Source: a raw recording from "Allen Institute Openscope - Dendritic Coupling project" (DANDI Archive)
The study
Awake, head-fixed mice, free to run on a wheel, watch a screen while a dual-beam two-photon mesoscope images two depths of a visual cortical area at once. After habituation to Gabor-patch sequences and natural movies, later sessions include violations of the learned patterns. The project tests predictive coding ideas about apical dendrites and somata.

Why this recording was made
It is one of many sessions, not chosen for what it shows, and may be uneventful. Female mouse 655580 (Rbp4-Cre;Camk2a-tTA;Ai93, 110 days old), primary visual cortex. GCaMP6f in layer 5 pyramidal neurons brightens as calcium rises with activity. Left: nominal depth 19 µm, aimed at apical dendrites. Right: 345 µm, aimed at cell bodies. Bright cells can ghost at the same spot in the other panel. Clip 0 to 50.12 s, 160 frames, each averaging 3 raw frames (9.5 Hz); motion-corrected and denoised by the authors; fixed contrast set separately per panel, gamma 0.7; scale not recorded; view may be rotated or mirrored. Gabor sequences run throughout (four 0.3 s images, 0.3 s blank, every 1.5 s); pattern-violating ones at 7.9–10.6 and 22.9–25.6 s. Mean running speed is 6–17 cm/s until 17.5 s, 2 cm/s to 20 s, then 0.

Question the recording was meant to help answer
Does coupling between apical dendrites and somata depend on how well visual input matches predictions?

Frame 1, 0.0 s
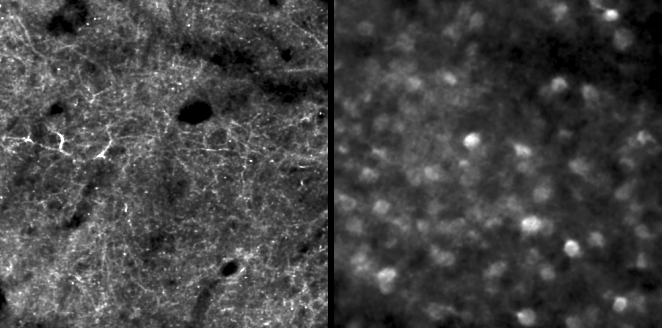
Layer 5 pyramidal neurons span this piece of visual cortex, with cell bodies deep and an apical trunk that climbs to layer 1 and branches into a tuft. From other work, basal and perisomatic inputs carry much of the feedforward visual drive, while the tuft receives feedback from higher areas and thalamus. Backpropagating spikes and tuft calcium spikes can link the two compartments. The experiment asks whether that link changes when a learned Gabor sequence is violated, as some predictive coding models propose.

In the shallow plane, tufts from many neurons interweave into a dense mesh of thin processes and bright puncta, some probably spines or dendrites cut in cross-section. Blood vessels, which lack GCaMP6f, leave dark holes and bands. In the deep plane, scattered somata sit in diffuse neuropil glow, and the dim corner probably lies under a surface vessel.

The mouse is running and seeing Gabor sequences. A few somata and one group of branching tuft dendrites are far brighter than their neighbours, suggesting sparse activity, though high resting expression could look the same until brightness changes. Nothing here shows which tuft belongs to which soma.

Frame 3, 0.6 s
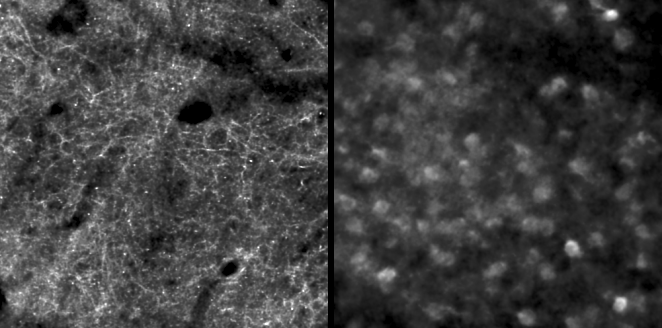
The brightest tuft group and several somata were in the middle of brief calcium transients at the start, and these have now decayed. This settles the earlier doubt for those cells: their brightness was activity, not high resting expression. The tuft branches fade together into the mesh within about 0.3 s, so they probably belong to one neuron and shared one event, either a backpropagating spike burst or a tuft calcium spike. Thin dendrites generally clear calcium quickly because they have much membrane for their volume.

Somata dim on staggered schedules. One is near baseline by 0.3 s, while another stays bright until then and fades by 0.6 s. A third brightens at 0.3 s and then declines, so the neurons are firing at different times, possibly tuned to different Gabor images. A few somata stay bright, from continued firing or high baseline. No violation has occurred yet, and the tuft's parent soma remains unidentified.

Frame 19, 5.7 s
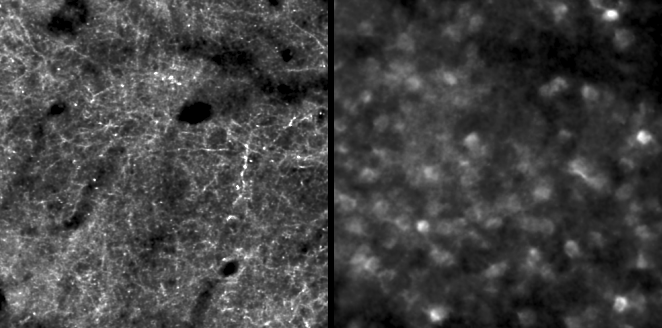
Layer 5 neurons keep firing sparsely and in turn while the learned sequences run. One persistently bright soma flares at 1.6 s, then decays over about two seconds to only slightly above its high starting level, so it adds bursts to a raised baseline or sustained firing. At 2.5–2.8 s three other somata flare within a frame or two of each other, and further cells peak at about 4.1 and 4.7 s, while most neighbours barely change.

In layer 1, one branch brightens by 4.4 s and fades. By 5.7 s a long beaded dendrite and a separate cluster of puncta are bright, and the different timing suggests several neurons or branches are involved. Calcium spread along the dendrite fits a backpropagating burst or a dendritic spike. A soma at the field's edge, which also fired just after the start, turns on with it, as do several other somata, so one coincidence cannot pair them.

In the deep plane, an oblique process brightens at 3.2 s, dims, then brightens again at 5.7 s. It is probably a dendrite crossing the plane, and its first event lacks a matching tuft signal, which argues against ghosting. No violation has occurred.

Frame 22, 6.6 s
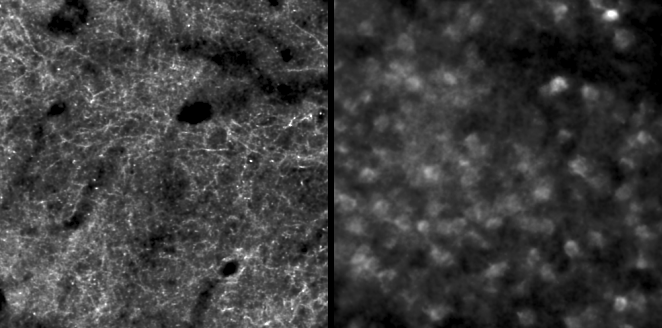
Most of the neurons active at 5.7 s have stopped or slowed their firing, and calcium is being cleared. The long beaded tuft dendrite peaks at 6.0 s, then drops into the mesh along its whole length by 6.3 s. Such a joint decline fits one shared event better than independent synaptic inputs. The neighbouring branch is also brightest at 6.0 s, but it fades more slowly, through 6.6 s, while the separate puncta have already dimmed by 6.0 s, which supports distinct sources.

Somata remain staggered. The edge soma that turned on with the beaded dendrite peaks in the same frame, 6.0 s, and falls back by 6.3 s, so it is one possible parent. Another brightens only at 6.3 s and is fading by 6.6 s.

The oblique deep dendrite fades together with the beaded tuft branch, and they lie at about the same lateral position. Their different shapes argue against ghosting, so they too could belong to one neuron. That is only a guess: several other cells fade at this time, and the deep process's event at 3.2 s had no tuft counterpart. No violation has occurred yet.

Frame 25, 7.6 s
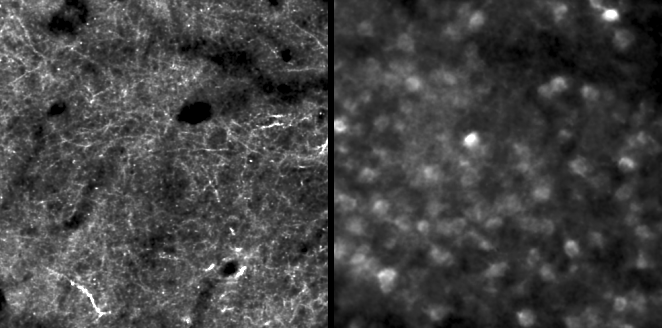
Layer 5 neurons pass from a lull into a new burst of activity in both compartments, just before the first violation at 7.9 s, so a response to unexpected images cannot explain it. Two somata flicker at 6.9 s and are dim again by 7.3 s, when another soma begins a strong transient that is still rising at 7.6 s. At least three more somata have joined by then, while most neighbours stay near baseline.

In layer 1, a tuft dendrite first shows as a beaded line at 7.3 s, then fills with calcium along its length by 7.6 s. Such a large, branch-wide rise fits a dendritic calcium spike or a backpropagating burst better than a few scattered synapses. Processes beside a vessel and near one edge also light up by 7.6 s, suggesting shared drive from a learned image, running or arousal, or one neuron's spread-out tuft.

One newly active soma lies beneath an end of the filled dendrite, but the dendrite visibly starts first and tufts spread laterally, so their pairing is unproven.

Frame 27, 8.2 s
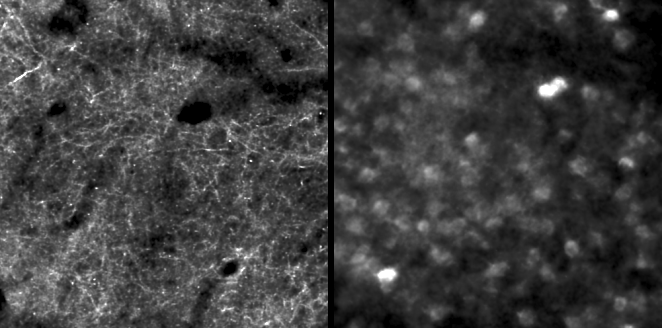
Layer 5 activity shifts to different cells and branches as the violating sequences begin at 7.9 s. Two touching somata jump from near baseline to intense by 7.9 s. One stays at full brightness through 8.2 s while its neighbour dims slightly, so they are probably separate neurons sharing input, with some signal spilling between them. They are already bright at 7.9 s, and retinal-to-cortical delay plus GCaMP6f rise time make that too early for a response to surprise. The unexpected image may also fall later in the sequence.

In layer 1, the dendrite filled at 7.6 s fades by 7.9 s and is in the mesh by 8.2 s, along with the perivascular processes. A different branch lights up by 7.9 s and is already dimming, with no bright soma directly beneath.

The soma under the first dendrite instead brightens as that dendrite fades. This weakens their pairing, though larger somata also clear calcium more slowly.

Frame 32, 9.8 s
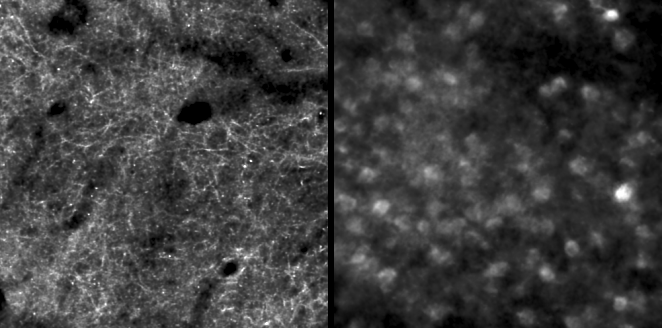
Layer 5 activity falls into a lull during the first violating sequence, then one new neuron fires strongly. The tuft branch still glowing at 8.2 s merges into the mesh by 8.5 s, whereas the touching somata and another bright soma fade smoothly over more than a second. Their firing has probably stopped or slowed, leaving calcium clearance and indicator decay. Within the pair, the brighter soma falls below its neighbour, supporting two separate neurons.

A soma that had been dim turns on between 9.1 and 9.5 s and is brighter still at 9.8 s; two others brighten more weakly. The next sequence starts only at about 9.4 s, so the strong response more likely follows late images of the first sequence or the blank. It could reflect violation, ordinary tuning, or chance; one trial cannot decide.

Layer 1 shows no clear matching event. Backpropagation may have been weak, but this neuron's tuft could equally lie outside the imaged plane, so uncoupling is not shown.

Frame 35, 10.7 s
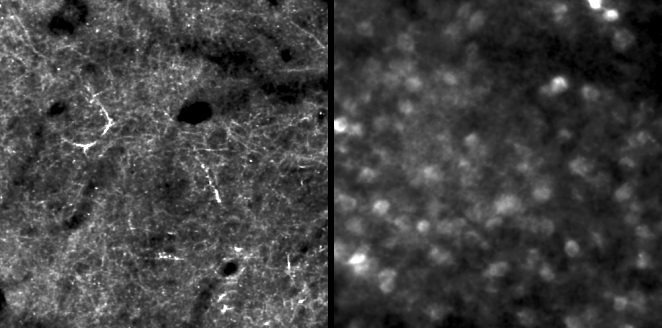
Layer 5 tufts switch on in several places at once, the most spatially scattered layer 1 event so far. At 10.1 s only one beaded dendrite, which also filled at 5.7–6.0 s, shows faint hot spots, along with the same edge soma that fired with it then. By 10.4 s different structures are filled: a branching dendrite, a beaded line and separate clusters, some beside a vessel. They remain bright at 10.7 s, when another short segment joins. Filling along whole branches fits dendritic calcium spikes or backpropagating bursts. The shared onset could mean one wide tuft, or several neurons receiving common feedback or arousal drive.

Somata keep taking turns. The neuron that peaked at 9.8 s has lost more than half its signal by 10.1 s, when another flares. Two more somata, one at the field's edge, turn on with the tufts by 10.4 s, and others follow by 10.7 s. None lies directly beneath a lit branch, so pairing stays open.

The onset falls late in the second violating sequence. In an earlier study using this sequence design, only the fourth image is replaced [PMC10192216]; if so here, the unexpected image would start at about 10.3 s, barely before the tufts fill. A mismatch response is possible, but branch-wide tuft events also preceded any violation, and the mouse is running.

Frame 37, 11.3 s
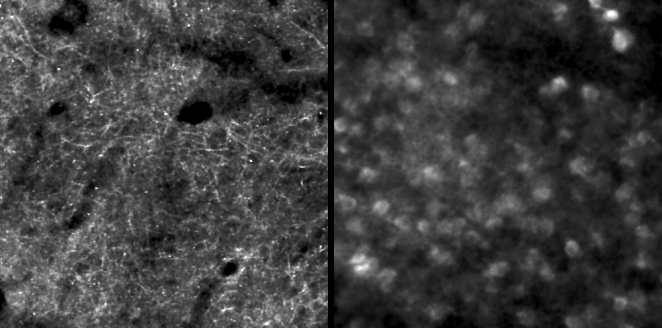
The layer 5 tufts end their broad event almost together, while somata hand activity on to other cells. The branching dendrite and the beaded line, filled at 10.7 s, fall most of the way into the mesh by 11.0 s and are nearly gone by 11.3 s. This joint decline across separated segments fits one wide tuft or a shared drive that stopped. The short segment that joined last is still bright at 11.0 s, so it may have another source. The decline spans the blank after the violating sequences, but calcium clearance in thin dendrites could explain it without any change in input.

Two adjacent somata prove separable: one dims as its neighbour brightens at 11.0 s, then both decline. The edge soma that turned on with the tufts stays bright until 11.0 s, consistent with slower somatic clearance or longer firing.

Another soma turns on strongly between 11.0 and 11.3 s, after ordinary sequences resume at about 10.9 s, so no violation is needed to explain it. No new layer 1 event accompanies it.

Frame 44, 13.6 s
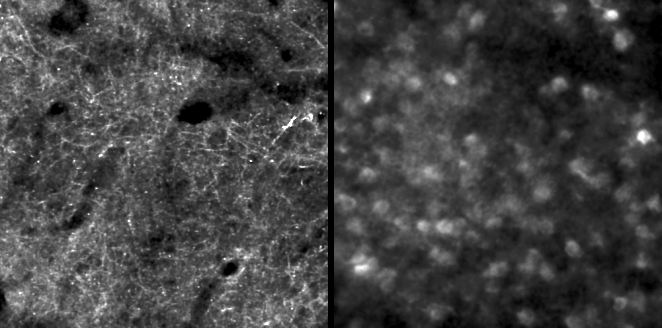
Layer 5 neurons keep taking turns through ordinary sequences, then a compact tuft event starts, showing again that strong layer 1 activity needs no violation. One soma peaks at 11.7 s and has lost most of its signal by 12.6 s. A small tuft branch is lit around 11.7–12.0 s, from a local dendritic event or a neuron whose other branches lie outside the plane.

At 12.3 s a soma at the field's margin jumps to a strong peak in the same frame as a few short, separated tuft segments, and the segments fade faster than the soma, as thin dendrites should. They could be one neuron firing a burst that fills its tuft, but other somata brighten too, so a single coincidence does not prove it.

By 13.2 s a thicker, branching tuft dendrite has filled, along with the oblique process in the deep plane. By 13.6 s the tuft is brighter and a thinner branch continues from it. Their shapes differ, so ghosting is unlikely, but shared timing alone does not make them one neuron.

A soma lying close beneath the tuft's end switches on sharply only by 13.6 s, as several others brighten. If they are connected, the tuft's calcium rose visibly first, but this soma also fired at 2.5–2.8 s without that branch, so coincidence remains plausible.

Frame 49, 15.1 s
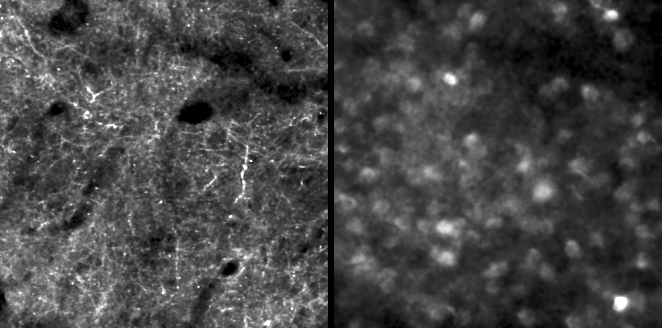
Layer 5 tufts fill with calcium in many separate places as an ordinary sequence ends, the most extensive layer 1 event so far. If sequences start at 7.9 s and every 1.5 s before and after, the events near 7.6, 10.4, 13.2 and 15.1 s all fall during the last two images or just into the blank. This weakens the mismatch reading at 10.4 s, since ordinary sequences recruit tufts at the same point; tuning to late images is possible, but branches differ and trials are few.

One beaded dendrite, the one that filled at 5.7–6.0 s, shows scattered hot spots from 14.2 s, partly lights at 14.5 s, then fills by 15.1 s. Local synaptic calcium may have preceded a dendritic spike or backpropagating burst. The same edge soma rises with it again, bright at 14.5 s, dimmer at 14.8 s and brightest at 15.1 s. With their shared events at 6.0 s and, faintly, 10.1 s, they are a plausible soma–tuft pair, although no connecting trunk is visible and the soma's burst at 0.9 s had little tuft counterpart. A broad soma near a short lit segment brightens too.

The earlier tuft fades by 14.2 s while the soma near its end stays bright through 13.9 s, compatible with slower somatic clearance. Elsewhere, one soma jumps at 13.9 s and decays for about a second.

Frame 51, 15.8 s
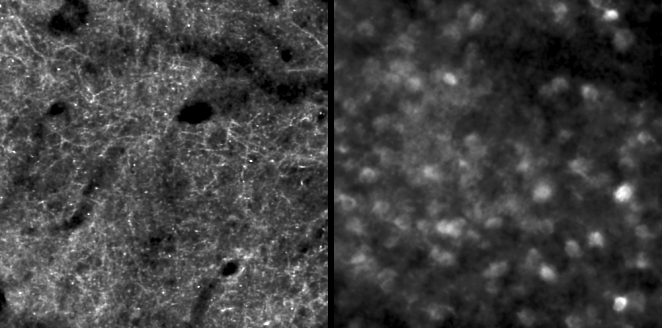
Layer 5 activity moves from the tufts to a new set of somata as one sequence gives way to the next. The widespread tuft event collapses quickly: the branched group and the short segment are largely in the mesh by 15.4 s, while the beaded dendrite keeps some hot spots until then and is gone by 15.8 s. This spans the expected blank, as at 10.7–11.3 s, so lost visual drive or simple calcium clearance could explain it.

Meanwhile one soma jumps from near baseline by 15.4 s and is brighter still at 15.8 s, and two others climb more gradually. The first onset is too early for the new sequence and better fits late images, their offset or running; the slower rises could include early-image drive. No comparable new tuft event accompanies them, but their tufts may lie outside the plane.

The broad soma near the short segment peaks slightly at 15.4 s, after that segment has faded, then dims. Slower somatic calcium could produce this lag, so pairing remains possible but unproven.

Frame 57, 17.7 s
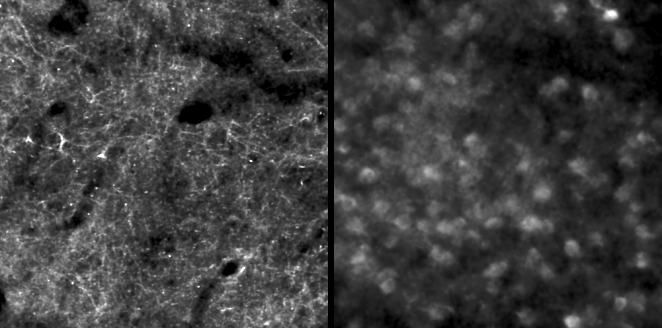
Layer 5 somata keep taking turns while layer 1 stays mostly quiet until 17.7 s, when tuft dendrites flash abruptly. The cells active at 15.8 s dim by 16.1 s, just as a soma near the field's edge fires strongly, then decays over about a second. A touching pair peaks at 16.7 s, and another edge soma, on by 16.7 s, peaks at 17.0 s and fades.

The oblique deep process brightens at 16.7–17.0 s without a tuft partner, further weakening its proposed link to the layer 1 dendrites.

By 17.7 s three short, thick, forked dendritic segments light up together. They are in the same places as the tuft group that was bright at the start, so one tuft has probably fired again, by a dendritic spike or backpropagating burst, with its branch points crossing the plane. No soma directly beneath them joins, but one soma well to the side brightens in the same frame, and it was also bright with this tuft at 0.0 s and fell with it. Tufts spread laterally, so it may be the parent; two coincidences make it a candidate, not proof.

The timing fits the third or fourth image of a cycle, but the preceding cycle brought no comparable tuft event, so the drive is not reliable. Running is also slowing about now, with no violation.

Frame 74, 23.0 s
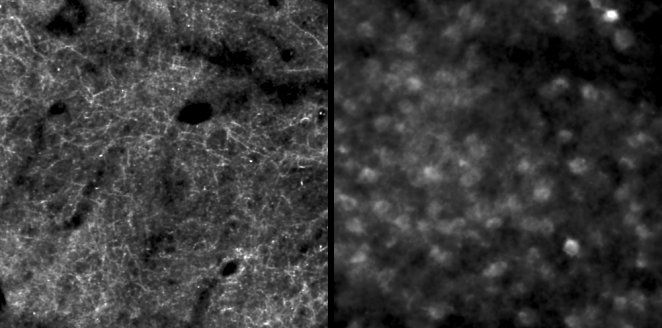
Layer 5 activity thins out as the mouse slows and stops, leaving both compartments mostly quiet before the second violation block. At 18.0 s small tuft segments near the edge light up as the forked ones fade, and the persistently bright soma flares again, as it did at 1.6 s. By 19.2 s the dendrite that filled at 7.6 s fills once more, then fades from 19.5 s. Two somata fire by 19.5 s, neither beneath it.

One of them peaks at 19.9 s together with a few short, separated tuft segments. The same soma and the same segments peaked together at 12.3 s, so they are probably one neuron: the pairing now rests on repeated shared timing, though no trunk is visible.

From about 20.5 to 22.1 s almost no cell or branch is active. In other work on layer 5 of mouse visual cortex, running raised activity without changing soma–tuft coupling [PMC6974354], so its loss may contribute, alongside adaptation or chance. The tuft events from 18.0 to 19.5 s again start late in their cycles, but the cycles that follow bring none, so late images alone do not reliably recruit tufts.

One soma starts to rise at 22.4 s, peaks at 22.7 s and is already fading at 23.0 s. It therefore fired before the violation block begins at 22.9 s and cannot be a surprise response. No tuft event accompanies it.

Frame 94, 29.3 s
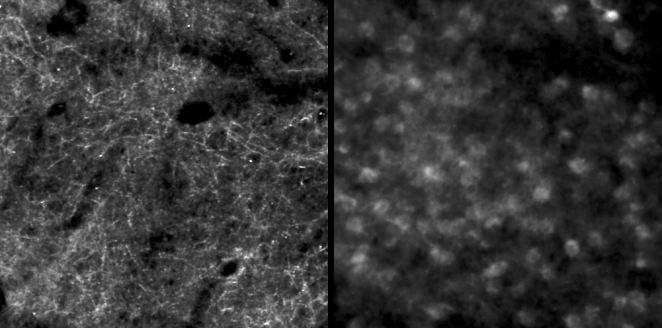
Layer 5 somata fire one after another in the second violation block, then both compartments almost stop. The soma that peaked at 22.7 s is back near baseline by 23.6 s. A second turns on at 23.3 s and peaks at 23.6 s, a third jumps between 24.0 and 24.3 s, and a fourth lights at 24.6 s; all have largely faded by 25.5 s.

In an earlier study using this sequence design, only the fourth image is replaced [PMC10192216]. If so here, the unexpected image would come at about 23.8–24.1 s, so the second soma fired too early for surprise. The third and fourth follow it and could be mismatch responses, but the third soma has also fired repeatedly in ordinary sequences (11.0, 12.3, 19.9 s), and one trial cannot separate surprise from tuning or chance. The second violating sequence brings no comparable burst.

Layer 1 shows no branch-wide event at any point in the block, unlike the broad one during the first block, when the mouse was running. Violations alone therefore do not reliably recruit tufts; stillness or lower arousal may contribute, since tufts were also silent just before.

From 26 s to 29.3 s both compartments are nearly static, with at most a faint rise in one edge branch near 28.7 s. The persistently bright soma is at its lowest and steadiest, favouring a raised baseline over continued bursting.

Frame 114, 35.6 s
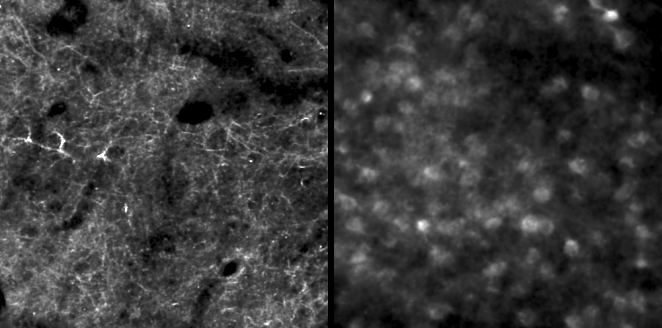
Layer 5 tufts recover strong activity while the mouse sits still and ordinary sequences run, so neither running nor a violation is required. After two more quiet seconds, the edge branch that filled at 6.0 and 13.6 s lights again at 31.2–31.8 s and is largely gone by 32.5 s. Such repeats suggest recurring drive to one dendrite. A soma at a distant edge is brightest at 31.5 s, too far away to pair by position. Another soma flares alone at 33.1 s, and at 34.0–34.4 s a short thick segment at the field's margin fills as a compact soma far from it brightens.

By 35.6 s thick forked tuft segments, joined by a thin branch, are brightly filled, still bright at 35.9 s and gone by 36.2 s. They overlie the segments that lit at 0.0 and 17.7 s, so this is the same tuft, firing a dendritic spike or backpropagating burst. The soma well to its side that brightened with it both times does so again, peaking at 35.6–35.9 s, and it has no other strong event. Three matches out of three make it the probable parent, although the connecting trunk is not visible. Tuft and soma rise within the same frame, so which started first cannot be told.

The event falls at the same phase as at 17.7 s, during the third image, which fits tuning, but most cycles bring no response. A second, compact soma is bright from 35.3 s, before the tuft.

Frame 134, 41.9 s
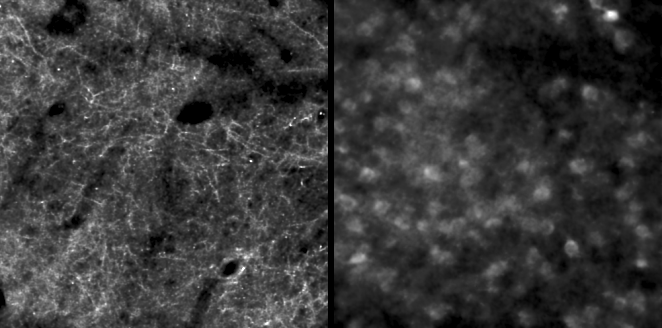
Layer 5 neurons fire in scattered bursts while the mouse sits still and ordinary sequences run. The forked tuft is back in the mesh by 36.2 s. At 37.2 s the dendrite seen at 7.6 and 19.2 s fills a third time, and the compact soma bright at 35.6 s fires again. By 37.5–37.8 s it has given way to other tuft segments, while several somata turn on.

Among these, a few short segments and a soma at the field's margin peak together at 37.8 s. The same segments and soma did so at 12.3 and 19.9 s, so they are very probably one neuron, and its tuft and soma fire together whether the mouse runs or sits still. The soma's weaker rises, as at 7.6 s, had no clear tuft signal, as expected if small bursts fail to invade the tuft; in other work almost all tuft events appear in the soma, but about 40% of somatic events are lost on the way up [PMC6974354].

Other somata then take turns, peaking at 38.8, 39.1 and 40.0 s. At 40.3–40.7 s the edge branch and a forked branch across the field fill together; another beaded segment is lit at 41.0 s, and only hot spots remain by 41.9 s.

By the earlier timing these tuft events start at 37.2, 37.5 and 40.3 s, in the third or fourth image, so late images still dominate tuft recruitment.

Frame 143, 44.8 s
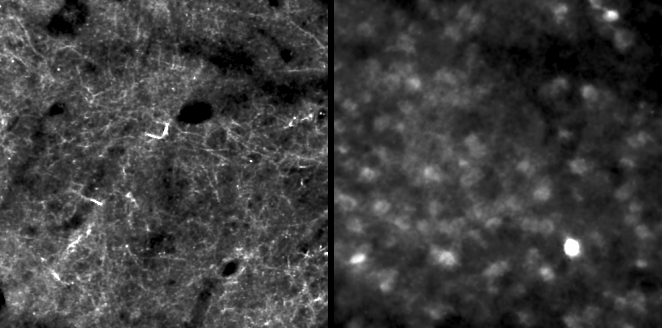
Layer 5 neurons leave a quiet spell with activity first in the tufts, then in somata, then in both compartments, with no violation and the mouse still. By 42.6 s several separated tuft segments fill together, including two beaded lines and pieces beside vessels, and they stay bright at 42.9 s. These are the segments that lit during the first violation block at 10.4 s, so that tuft response needs no surprise. The branching dendrite that lit with them then stays dark now, so at 10.4 s at least two neurons, or two independent branches, were active, while this set repeating together probably belongs to one wide tuft. No soma in view clearly brightens; in other work almost all tuft events are also present in the soma [PMC6974354], so the parent probably lies outside the plane or field.

Those segments are back in the mesh by 43.5 s, when two distant somata are bright. One soon fades, but the other peaks near 43.8 s and still glows at 44.8 s.

By 44.8 s a different set of tuft branches is lit, and a soma previously ring-shaped, its nucleus excluding indicator, is intensely bright throughout as others brighten modestly. Their shared onset is a single coincidence, so pairing is unproven. By the earlier timing, the 42.6 s event falls in the first image, an exception among mostly late tuft onsets, and the 44.8 s event peaks late.

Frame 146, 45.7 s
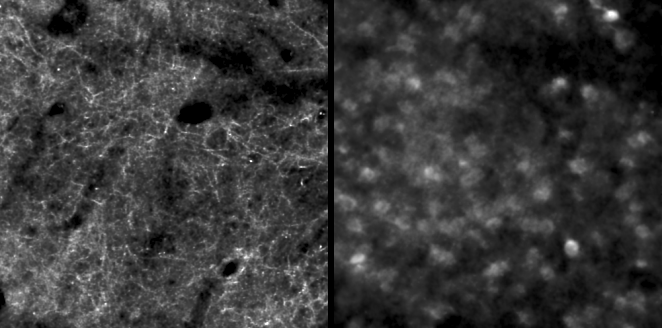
Layer 5 activity drains out of the tufts first, while somata clear more slowly and two others take a turn. The longest beaded tuft branch is nearly back in the mesh by 45.1 s. The bent segment near a vessel and the branches by the edge linger to then and are mostly gone by 45.4 s. They started brighter or fired longer, so this does not require separate neurons.

The intense soma stays near its peak through 45.1 s, then declines steadily through 45.7 s without a second rise, as expected if its burst ended and calcium was being cleared. Its nucleus starts to look darker than its rim again, so its earlier uniform brightness was probably cytoplasmic signal spilling over and clipping on the display.

One soma flares by 45.1 s, and another peaks near 45.4 s; both then dim. By the earlier timing these rises fall around the blank, favouring late-image or offset drive over the next sequence. No new tuft event accompanies them, but their tufts may lie outside the plane.

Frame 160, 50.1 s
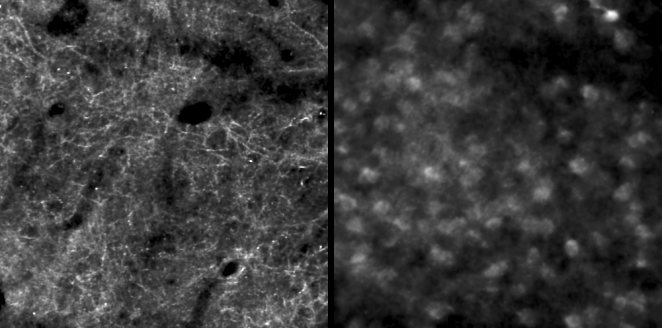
Layer 5 activity drains into another lull, with the mouse still and ordinary sequences continuing. The formerly intense soma keeps clearing calcium, but its decline pauses at 46.0–46.3 s and a small rise at 46.6 s suggests a brief renewed burst. It then settles near baseline by about 47.3 s, with its rim distinct from its nucleus.

A soma at the field's edge is intensely bright at 46.3 s and near baseline by 47.3 s, so it fired a brief burst without a branch-wide tuft event in view. It fires again, more weakly, at 49.5 s. A second soma brightens modestly at 46.0 and 49.5 s. Both times are late in the cycle for the edge soma by the earlier timing, but it stays dim at 47.9 s, also late, so if it is tuned to a late image it responds unreliably.

In layer 1 a short beaded branch lights up at 47.6–47.9 s with no soma clearly joining, which would fit a local event or a partly imaged tuft. It is gone by 48.5 s, and at 50.1 s both compartments are quiet.

The neurons paired by repeated timing stay silent here, and with only two violation blocks, differing in running, this clip cannot show whether prediction changes coupling.

